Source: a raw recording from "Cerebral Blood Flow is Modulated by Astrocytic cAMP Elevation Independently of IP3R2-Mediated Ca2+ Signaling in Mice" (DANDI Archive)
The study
The authors ask whether a rise in cAMP in mouse cortical astrocytes changes blood vessel diameter, and whether that needs calcium release through IP3 receptor type 2 (IP3R2). bPAC, a bacterial enzyme that makes cAMP under blue light, is expressed in astrocytes by AAV.

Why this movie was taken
It is one of many recordings comparing wild-type and IP3R2-knockout mice, with startle and whisker stimulation as other comparisons. This mouse is an awake 20-week-old IP3R2 wild-type male with bPAC. Somatosensory cortex is seen from above with a one-photon macroscope. Left: fluorescence of a red astrocytic calcium indicator, brighter when calcium rises; vessels are dark and single cells are not resolved. Right: smoothed brightness change from the first 14 s (mid-grey none, white brighter, black dimmer; ±24.2%). Blue light is on from 14.2 to 15.2 s; the even flash then is light leaking into the camera. The clip runs 0 to 89.4 s, about 0.6 s per frame (three 5 Hz frames averaged), cut from a longer recording. Motion and bleaching are uncorrected; blood volume and movement also alter brightness. Scale not recorded.

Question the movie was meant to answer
Does the astrocyte calcium signal change after the blue-light pulse in a wild-type mouse, and if so when, where and in which direction?

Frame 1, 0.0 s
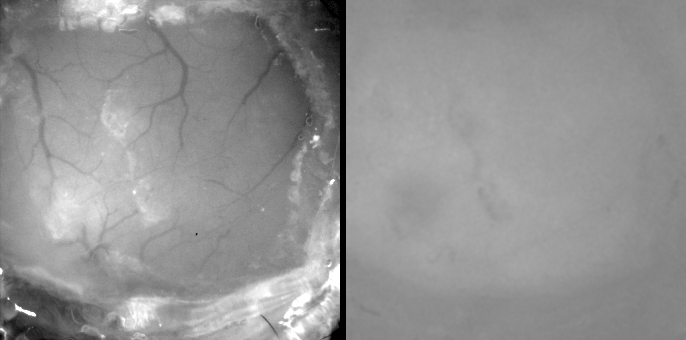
Astrocytes tile this awake mouse's somatosensory cortex, their fine processes contacting synapses and their endfeet wrapping the vessels, which appear here as dark branching trees because blood absorbs light. From other work, much of their large, cell-wide calcium signalling comes from Gq-coupled receptors, driven for example by noradrenaline during arousal: these generate IP3, which opens IP3R2 on the endoplasmic reticulum. This wild-type animal keeps that route. The blue pulse will make bPAC raise cAMP inside astrocytes directly, bypassing their receptors. The test is whether cAMP then changes calcium, perhaps through PKA or Epac acting on release or entry, and in which direction.

For now the astrocytes are unstimulated, and the indicator reports a pooled signal from many cells. It starts clearly above its 14 s average, and not evenly: about 7% around the bright lower-left tissue, 4% on the far side and only 2% over bone at the margin. An excess graded like this, confined mainly to cortex, suggests calcium still raised from something that happened before the clip. Bleaching at light-on is unlikely, because this clip is cut from about 50 s into the recording. The bright lower-left core and the edges of the bright central patches are raised less than their surroundings, probably because dense indicator or overlying tissue adds fluorescence that does not follow calcium.

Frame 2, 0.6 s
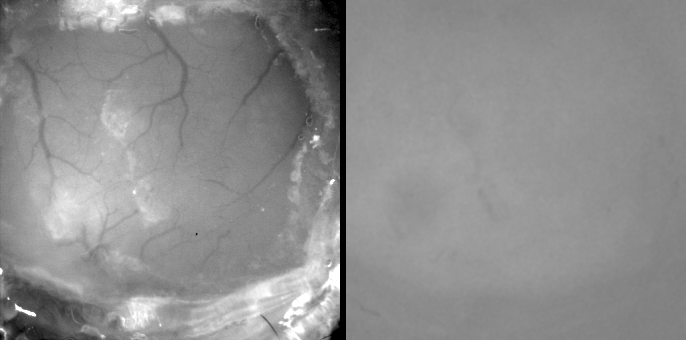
The astrocytes' pooled signal is falling back toward its pre-stimulus average, with no focus or moving edge. Cortex loses about 1 to 2 percentage points in 0.6 s, most on the upper-left side, while bone at the margin loses only a few tenths. A fall confined mainly to the indicator-bearing tissue fits calcium relaxing across many astrocytes together after an earlier rise. Bleaching or a drifting lamp would be expected to dim the margin in closer proportion. Blood volume could contribute, but no vessel tree appears in the change map.

The bright lower-left core still sits lower than its surroundings, so its smaller excess is holding rather than flickering. The dark traces beside the central patches fade in step with the falling tissue while the brain stays in place, as expected if these dense spots simply share less of the signal change.

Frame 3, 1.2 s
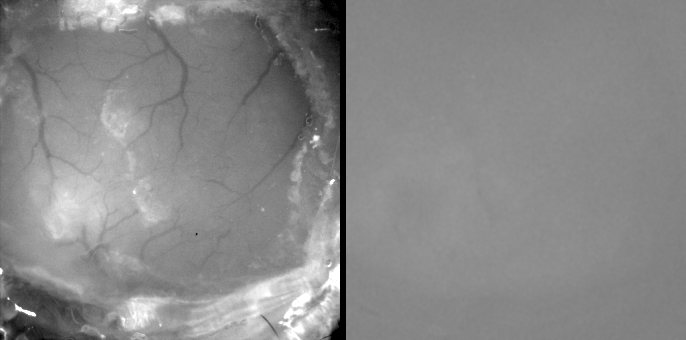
The astrocytes are still unstimulated, and their pooled signal keeps sliding toward its pre-stimulus average, about 3 to 4 percentage points lower over much of the cortex than in the first frame. A loss that quick could not continue at the same rate for long, so steady bleaching is a poor fit, and a light-on phase is unlikely this far into a longer recording. Calcium easing down from a mildly aroused state is the likelier reading, since noradrenaline-driven astrocyte events commonly decay over seconds. Rising blood volume would also dim the tissue, but the vessels absorb no more light than in the baseline that follows.

The bright lower-left tissue has lost less than its surroundings and now almost matches them. It began with a smaller offset, so the contrast fades as the rest of the cortex falls. The traces beside the central patches have nearly gone for the same reason.

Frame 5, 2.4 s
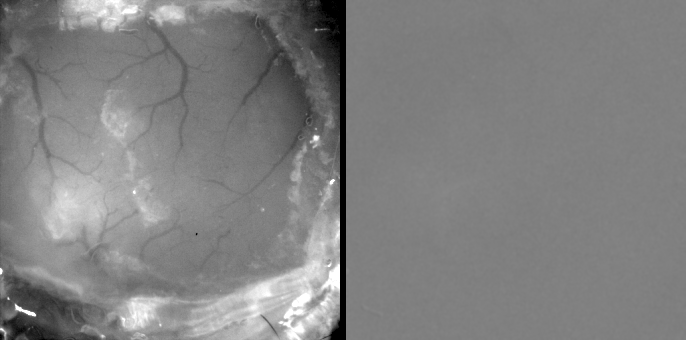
The astrocytes' pooled indicator signal has now come down to about its pre-stimulus average everywhere, still with no focus, wave or vessel-linked pattern. The fall was smooth, roughly another couple of percent since 1.2 s. The timing is informative. A steady decline would cross its 14 s average near the midpoint, about 7 s, but this one arrives at 2.4 s. The early drop must therefore be faster than what follows. With the imaging already running long before this clip, and the dimming largest in the tissue that started highest, calcium relaxing after mild arousal is a better explanation than bleaching or light settling, though behaviour is not seen.

The bright lower-left tissue now matches its neighbours, so its astrocytes show no separate calcium activity. The traces beside the central patches are gone too. Whether the signal levels off here will decide how well this baseline can reveal a cAMP-driven change.

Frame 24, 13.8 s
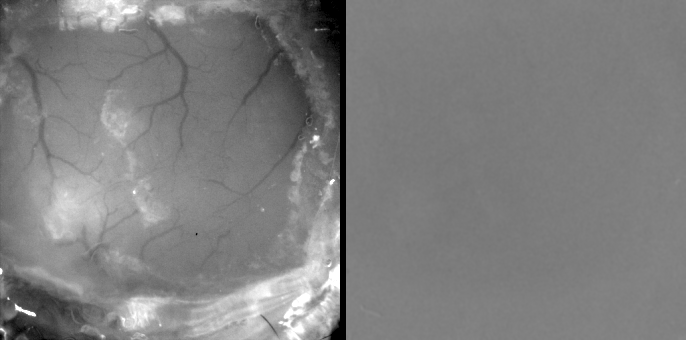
The astrocytes remain quiet right up to the blue pulse, which starts 0.4 s from now. Their pooled indicator signal stopped its early fall and has stayed within about 1.5% of its baseline average, ending slightly below it. No calcium wave, lasting hotspot or vessel-shaped pattern appears, and the surface vessels keep their width to within a few percent.

This levelling-off confirms that the initial decline was a brief phase and not constant-rate bleaching; the tail of a spontaneous astrocyte event fits it best. The signal also lifts by one to two percent around 10.2 s, most in the upper-left cortex, and is back down by 12.0 s. The central and far vessels absorb slightly less light at about the same moment, so a little less blood probably contributes; small arousal-linked calcium changes are also possible. The lift is too small to call an astrocyte event.

With bPAC not yet driven by the pulse, this gives a usable reference. A cAMP-linked calcium change should exceed this wobble and outlast the light leak.

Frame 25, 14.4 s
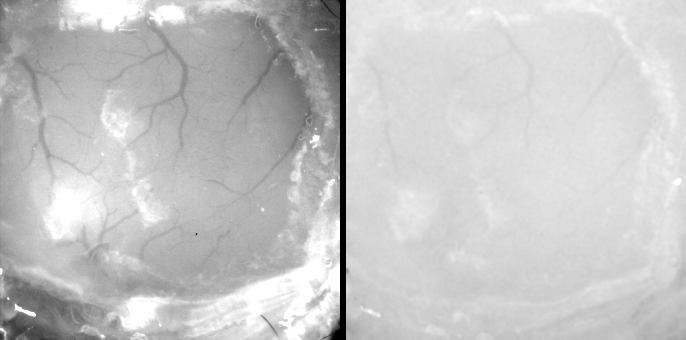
The blue pulse is now on, so bPAC in the astrocytes should be converting ATP to cAMP, but neither cAMP nor any calcium response to it can be read yet. The whole field, including bone and tissue at the window margin, jumps by roughly 17% within one frame. A signalling cascade running from cAMP through PKA or Epac to calcium would not start everywhere at once, nor in tissue outside the cortex, so this is light leak.

The unevenness is also optical: the surface vessels gain less than the tissue around them, probably because haemoglobin absorbs blue light strongly, while the lower-left patch and window rim gain more, as scattering or autofluorescent tissue would. The vessels show no clear change in width.

From other work, bPAC stays active for several seconds or more after light ends, so cAMP could keep accumulating after the flash. The first interpretable calcium reading comes after 15.2 s.

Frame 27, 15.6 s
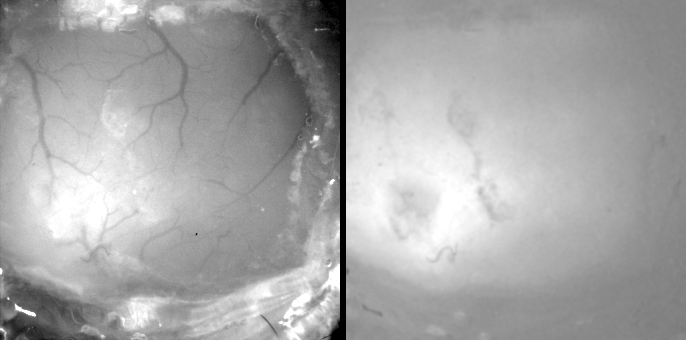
The astrocytes have responded: with the blue light now off, the calcium indicator is brighter across the cortex, strongest in the lower-left tissue, where it approaches the +24% limit, and tapering to about 7% on the far side. Bone at the margin has dropped from about 15% under the leak to 3%, which scattered light from the cortex can explain, so the leak has gone and this rise belongs to the tissue. A gradient was already emerging at 15.0 s under the fading leak, so the rise began within about a second of light onset. That suits cAMP made inside many astrocytes at once better than a wave spreading cell to cell. The gradient probably follows bPAC or indicator density, or illumination.

Blood volume would dim tissue, so it cannot explain this. Blue light can directly brighten some red indicators, however, so persistence or growth would favour calcium. The weaker gain in the bright lower-left core and central patches probably reflects static fluorescence diluting the change, not quiet astrocytes. A looping vessel stands out because it brightens less than its surroundings; it shows no clear width change.

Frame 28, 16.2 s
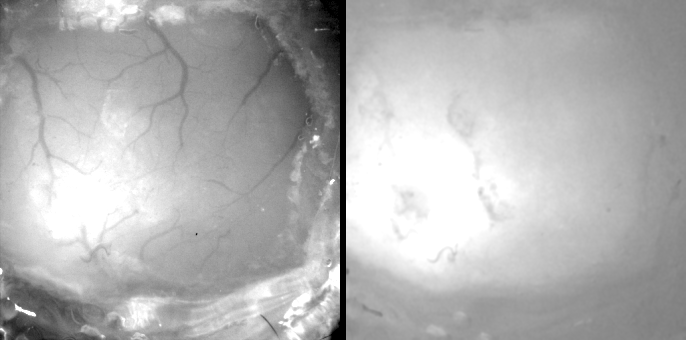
The astrocytes' calcium rise is still growing about a second after the blue light went off. Cortex brightens almost everywhere, and a broad area around the lower-left tissue now exceeds the +24% limit, while the bone margin gains only about 1%. Direct brightening of the indicator by blue light should fade once the light ends; in R-GECO1, a red indicator prone to it, it decays with a half-life under one second (PMC3586699). This growth therefore favours real calcium. It fits bPAC continuing to make cAMP, with calcium release or entry following, though the route cannot be seen. The flash may also have startled the mouse, and noradrenaline could contribute through IP3R2.

The white area's spread need not be a travelling wave: a fixed gradient rising everywhere would cross the limit progressively outward, and the far side is rising too, only less.

The bright lower-left core is also brightening, from about 17% to 22%, so it takes part in the response and still has range left. Its smaller fractional gain fits static fluorescence there. Vessels stand out because they gain less than the tissue; no width change is clear.

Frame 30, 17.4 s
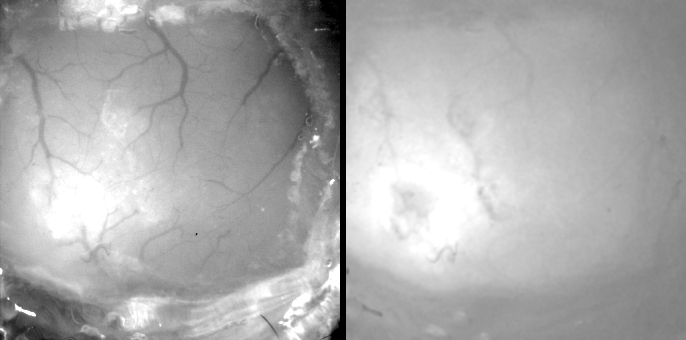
The astrocytes' calcium rise has peaked and begun to fall, about two seconds after the blue pulse ended. The signal was near its maximum at 16.2–16.8 s, then dropped across most of the cortex within 0.6 s. Only a ring around the lower-left core still exceeds the +24% limit, though the rest remains well above baseline. The outer parts dropped below the limit together, as expected when a graded response subsides rather than a wave retreats. Calcium pumping back into stores or fading release would lower it even if cAMP stayed high.

Some of the fall may be vascular. The large central vessel and parts of the left one now appear in the change map as faint, darker branches. If vessels merely gained less than tissue, their contrast should have been greatest at the peak, yet the central one absorbs about 15% more light than before the pulse, up from about 6% at 16.2 s, while the tissue dims. More blood in these vessels, perhaps from early dilation, would fit and would also dim the cortex. The brain has not moved sideways, so movement is a poor explanation; widths change by only a few percent.

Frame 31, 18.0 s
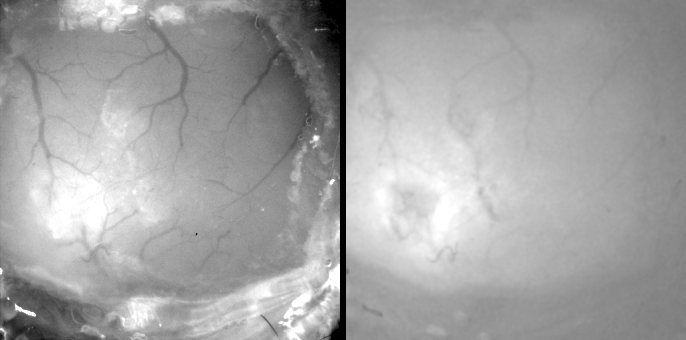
The astrocytes' pooled signal keeps falling, less than four seconds after light onset, yet stays above baseline across the cortex, most strongly around the lower-left core. Only two patches flanking that core still exceed the limit. Tissue with the largest gain is losing the most and the far side less, so a graded response is subsiding in place, with no retreating wave.

The vascular contribution now looks stronger. The central vessel and its branches are sharper in the change map, and the vessel toward the far upper side has appeared as well. These dark lines follow vessels running in different directions without obvious bright partner edges, which fits added blood or dilation better than sideways brain movement. Dilation is plausible at this delay, whether driven by cAMP, calcium, startle or neurons, but no widening is clear in the raw view. Extra blood would also dim the tissue, so calcium may be falling more slowly than the signal suggests.

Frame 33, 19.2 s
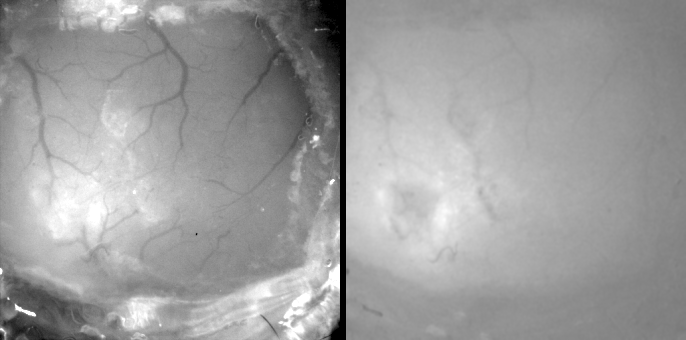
The astrocytes' pooled calcium signal continues to fall about four to five seconds after light onset, with no second rise or moving front. No broad area still exceeds the +24% limit, and only the flanks of the lower-left core stay strongly raised, near 19%. The far side has halved to about 5%, losing a similar share of its smaller gain, so the whole graded response is shrinking together. The decline fits calcium clearance outpacing release or entry, possibly while cAMP is still elevated, though cAMP itself is not measured.

The central vessel and its branches fade only partly in the change map. They still absorb about 10–15% more light than before the pulse, down from nearly 20% at 18.0 s, so a brief rise in vessel blood is probably easing rather than gone. No width change is clear.

The lower-left core still reads below its flanks now that nothing there is near the display limit. Static fluorescence diluting the fractional change is therefore the likeliest explanation.

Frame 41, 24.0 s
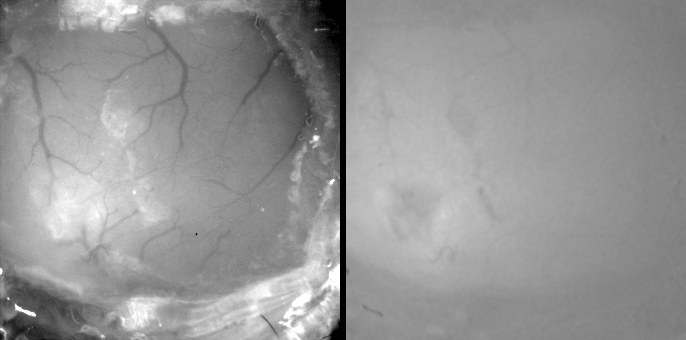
The astrocytes' decay is interrupted by a small rebound: the pooled signal levels at about 20.4–21.0 s, climbs by a little over 1% to a shoulder at 22.8 s, then drops again by 24.0 s. The rebound is broad, but strongest in the upper-left cortex and weakest around the lower-left core, so it does not repeat the light response's gradient. The central and far vessels absorb less light as it rises and recover afterwards, so less blood could lift the tissue; a small calcium release on top of the decay, perhaps favoured by lingering cAMP, is also possible.

Nearly nine seconds after the light went off, the flanks of the lower-left core remain near 13% and the far side near 3%, both above the baseline wobble. Residual release or entry, perhaps sustained by cAMP not yet degraded, probably keeps calcium up. Red indicators release calcium within a fraction of a second, and direct blue-light brightening of R-GECO1 fades in seconds (PMC3586699), so a slow indicator is unlikely to explain this tail.

The main gradient keeps its shape as it shrinks, with no moving front, so the same territories are relaxing in place. The central vessel tree is faint in the change map but still slightly more absorbing than before the pulse, without a clear change in width.

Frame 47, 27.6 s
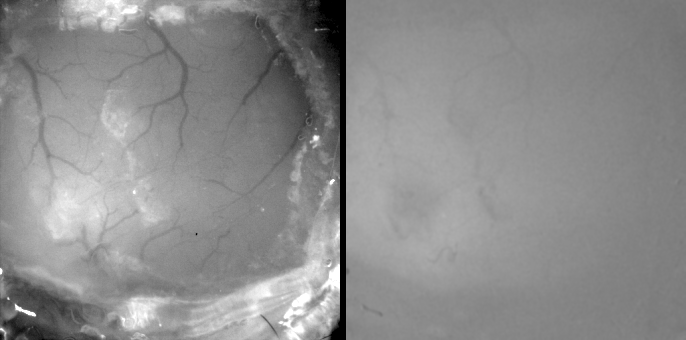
The astrocytes' calcium response is still draining away, more than 12 s after the blue light went off. The pooled signal completes a quick drop by about 25 s, then slips slowly, with a brief lift around 25.8 s that is no larger than the pre-stimulus wobble. Tissue flanking the lower-left core stays modestly raised, at about 8%, while the far side is only about 1.5% above its baseline. The gradient keeps flattening in place, so the territories that gained most are still recovering, with no travelling front. Residual cAMP may be sustaining a little calcium release or entry.

The central vessel tree comes and goes faintly in the change map, visible at 24.6 s, weaker by 26.4 s and back at 27.6 s, and its absorption of light follows the same sequence. Its earlier near-disappearance was therefore not a lasting end to a vascular change. With the brain steady sideways, small fluctuations in blood are the likeliest cause, and no vessel clearly changes width.

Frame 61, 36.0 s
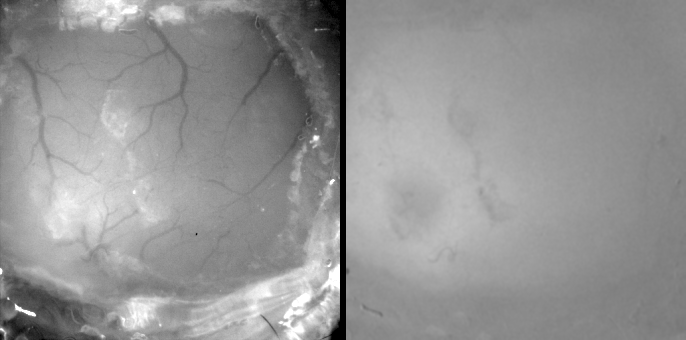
After holding almost level from 27.6 to about 34.8 s, the astrocytes' pooled calcium signal turns upward again by 36.0 s, about 21 s after the blue light ended. The slow decay had therefore settled onto a raised plateau. The new rise is only a few percent, but it exceeds the small flicker of the preceding seconds and spreads broadly over the cortex, most on the side nearer the lower-left core, while the bone margin hardly changes. It appears without a visible focus or front.

Calcium rising together across many astrocytes would fit a fresh noradrenergic input during spontaneous arousal or movement, or delayed release under lingering cAMP; behaviour and cAMP are not seen. Less blood is the main alternative: the central vessel tree fades in the change map as tissue brightens, so constriction or emptying could contribute, though no vessel clearly narrows. The core and central patches gain less, as expected where static fluorescence dilutes the change. Persistence will decide whether this is a true second response.

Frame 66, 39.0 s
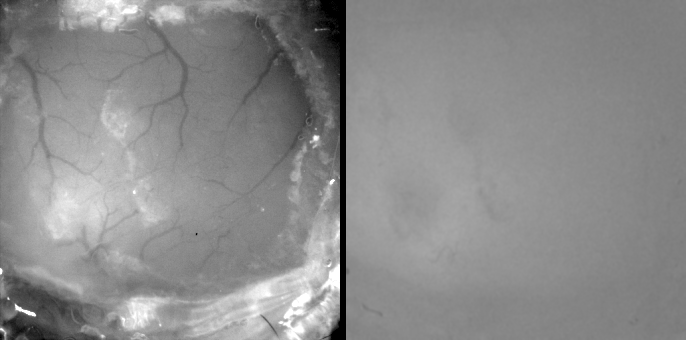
The astrocytes complete a second, smaller calcium event: the pooled signal peaks at about 36.6–37.2 s, more than 21 s after the blue light ended, then falls smoothly to a low, still slightly raised level by 39.0 s. Rising and falling over several frames, it is more than flicker, but it did not persist as a new sustained phase.

No light drove it directly, so a brief noradrenergic burst during arousal or movement is the likeliest trigger, probably acting through IP3R2; lingering cAMP might have amplified it. Less blood remains possible, but no vessel clearly narrows, nor does the central tree return distinctly as tissue dims.

The event follows much the same gradient as the light response, with no front. That shifts my reading of the gradient toward indicator density, illumination or shared astrocyte responsiveness, rather than bPAC density alone. The quick decline also makes slow indicator unbinding a poorer explanation for the earlier long tail.

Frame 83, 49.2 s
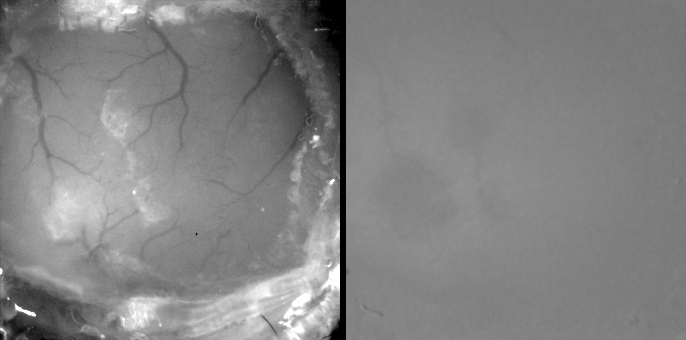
The astrocyte population shows no third sharp event, but its tail is not flat: the pooled signal drifts up by about one percent between 42 and 46.8 s, then falls by 49.2 s to about half or less of that level. The fall is largest around the lower-left core and smallest on the far side, the pattern of the light response, so it looks like a further step of calcium relaxing in the same astrocytes. It exceeds the usual wobble over most of the cortex.

The lower-left core meanwhile changes from a small, uneven dip into a broad, smooth one, ending about one percent above its pre-stimulus level where its surroundings hold about two; the upper central patch follows more weakly.

This corrects my static-fluorescence explanation, which cannot stand alone: simple dilution would shrink the contrast as the surroundings relax, yet it grew between 39 and 47.4 s. Clearance may be outlasting release in these astrocytes, perhaps with stores partly depleted. Because both sites are bright in the raw view, faster local bleaching or a small focus change is equally plausible. Local blood could also dim them; the left vessel reappears faintly at the end, without clear widening.

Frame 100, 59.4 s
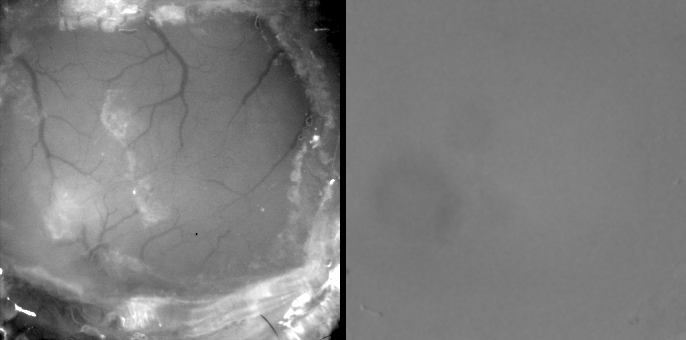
The astrocytes' raised calcium tail has essentially ended: about 44 s after the blue light went off, the pooled signal over most of the cortex is back at or slightly below its pre-stimulus level. The decline is slow, with small lifts no larger than the earlier wobble and no third event or travelling front. This fits clearance finally balancing residual release and entry, although bleaching over the minute could make recovery look more complete than it is.

The lower-left core is now a few percent below baseline, so its dip is a true fall in brightness and no longer just a weaker gain. It becomes rounder and clearer by about 52.8–55.8 s, then persists as the surroundings dim too. A calcium undershoot where the response was strong is possible, as is extra blood in small unresolved vessels. Its smooth outline cuts across the surface vessels, which also fits stronger local bleaching under uneven light. The left vessel fades from the change map, giving no support for sustained dilation there.

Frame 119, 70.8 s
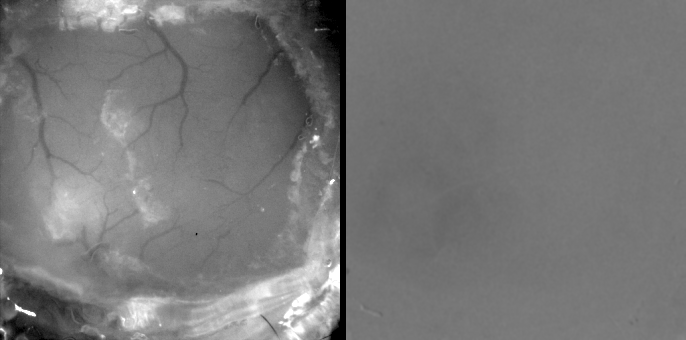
The astrocyte population has drifted about 2–4% below its pre-stimulus level, about 56 s after the blue light ended, with no new calcium event resembling the first two. The loss is largest in the half of the cortex that responded most. Calcium may be undershooting where stores or entry were most engaged, but bleaching or more blood could produce the same few-percent loss.

A brief vascular event interrupts the drift. From 64.8 s the tissue lifts by 2–3%, peaking at 66.0–66.6 s and gone by about 69.6 s. The lift is greater in the central and far cortex than around the core, unlike the light response. All the main vessel trees turn lighter together, absorbing roughly 10% less light, while the brain stays in place. Less blood, through slight constriction or emptying, explains this better than astrocyte calcium; no vessel clearly changes width.

The lower-left core nearly stops deepening while its surroundings dim toward it, so its sharp round dip becomes shallow and diffuse, extending toward the lower central patch. This weakens my local-bleaching explanation: faster bleaching there should have kept the contrast or increased it. A temporary local change in calcium, blood or focus fits better.

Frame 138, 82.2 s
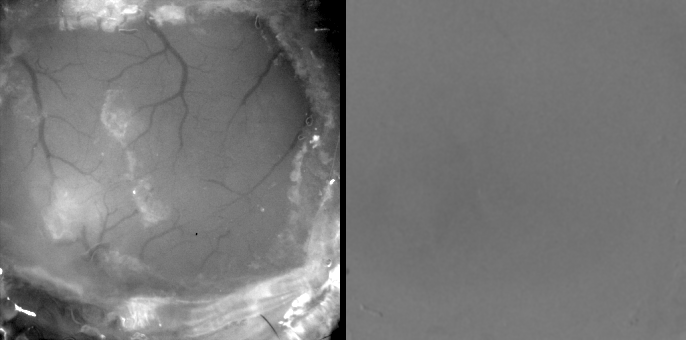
The astrocytes are quiet again, 67 s after the blue light ended, and their pooled calcium signal lies 2–4% below its pre-stimulus level with no third event. A lift of nearly 2% at 72.0–72.6 s is gone by 74.4 s. It covers the cortex almost evenly, and the vessels absorb about 10% less light at the same moment, so a brief loss of blood volume is likelier than calcium.

What changes is the pattern: the lower-left core and the half of the cortex that responded most now differ little from the rest, leaving only a faint, diffuse dimness between the core and the central patches. This local convergence fits calcium, blood or focus returning to normal there. The remaining deficit is fairly even and extends into the window margin, so slow bleaching or light drift now explains it better than a calcium undershoot confined to the strongest responders.

The vessel trees are almost absent from the change map and show no clear change in width, so nothing here supports a lasting vascular response.

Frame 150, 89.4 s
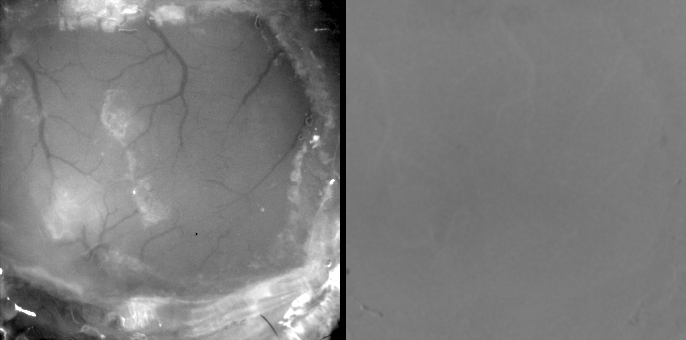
The astrocytes stay quiet until about 87 s, with no third calcium event. At the very end the tissue lifts by a percent or two, within the usual wobble, most on the far side and toward the margins, which is nearly the reverse of the light-response gradient. The central, left and lower-left vessel trees turn faintly lighter than their surroundings together, as they did at 66–67 s and again near 72 s. The main vessels absorb about 10% less light each time. Less blood, through slight constriction or emptying, would lighten vessels running in different directions; a small focus shift is the alternative, and no vessel clearly narrows. The clip ends before persistence can be judged. Part of the deficit I assigned to bleaching at 82.2 s is therefore reversible.

Overall, this wild-type cortex answered the pulse with a broad rise in its calcium indicator within about a second, peaking near 16.2–16.8 s and fading over tens of seconds. One recording cannot show that cAMP or IP3R2 caused it; a bPAC-free control and the knockout are needed.

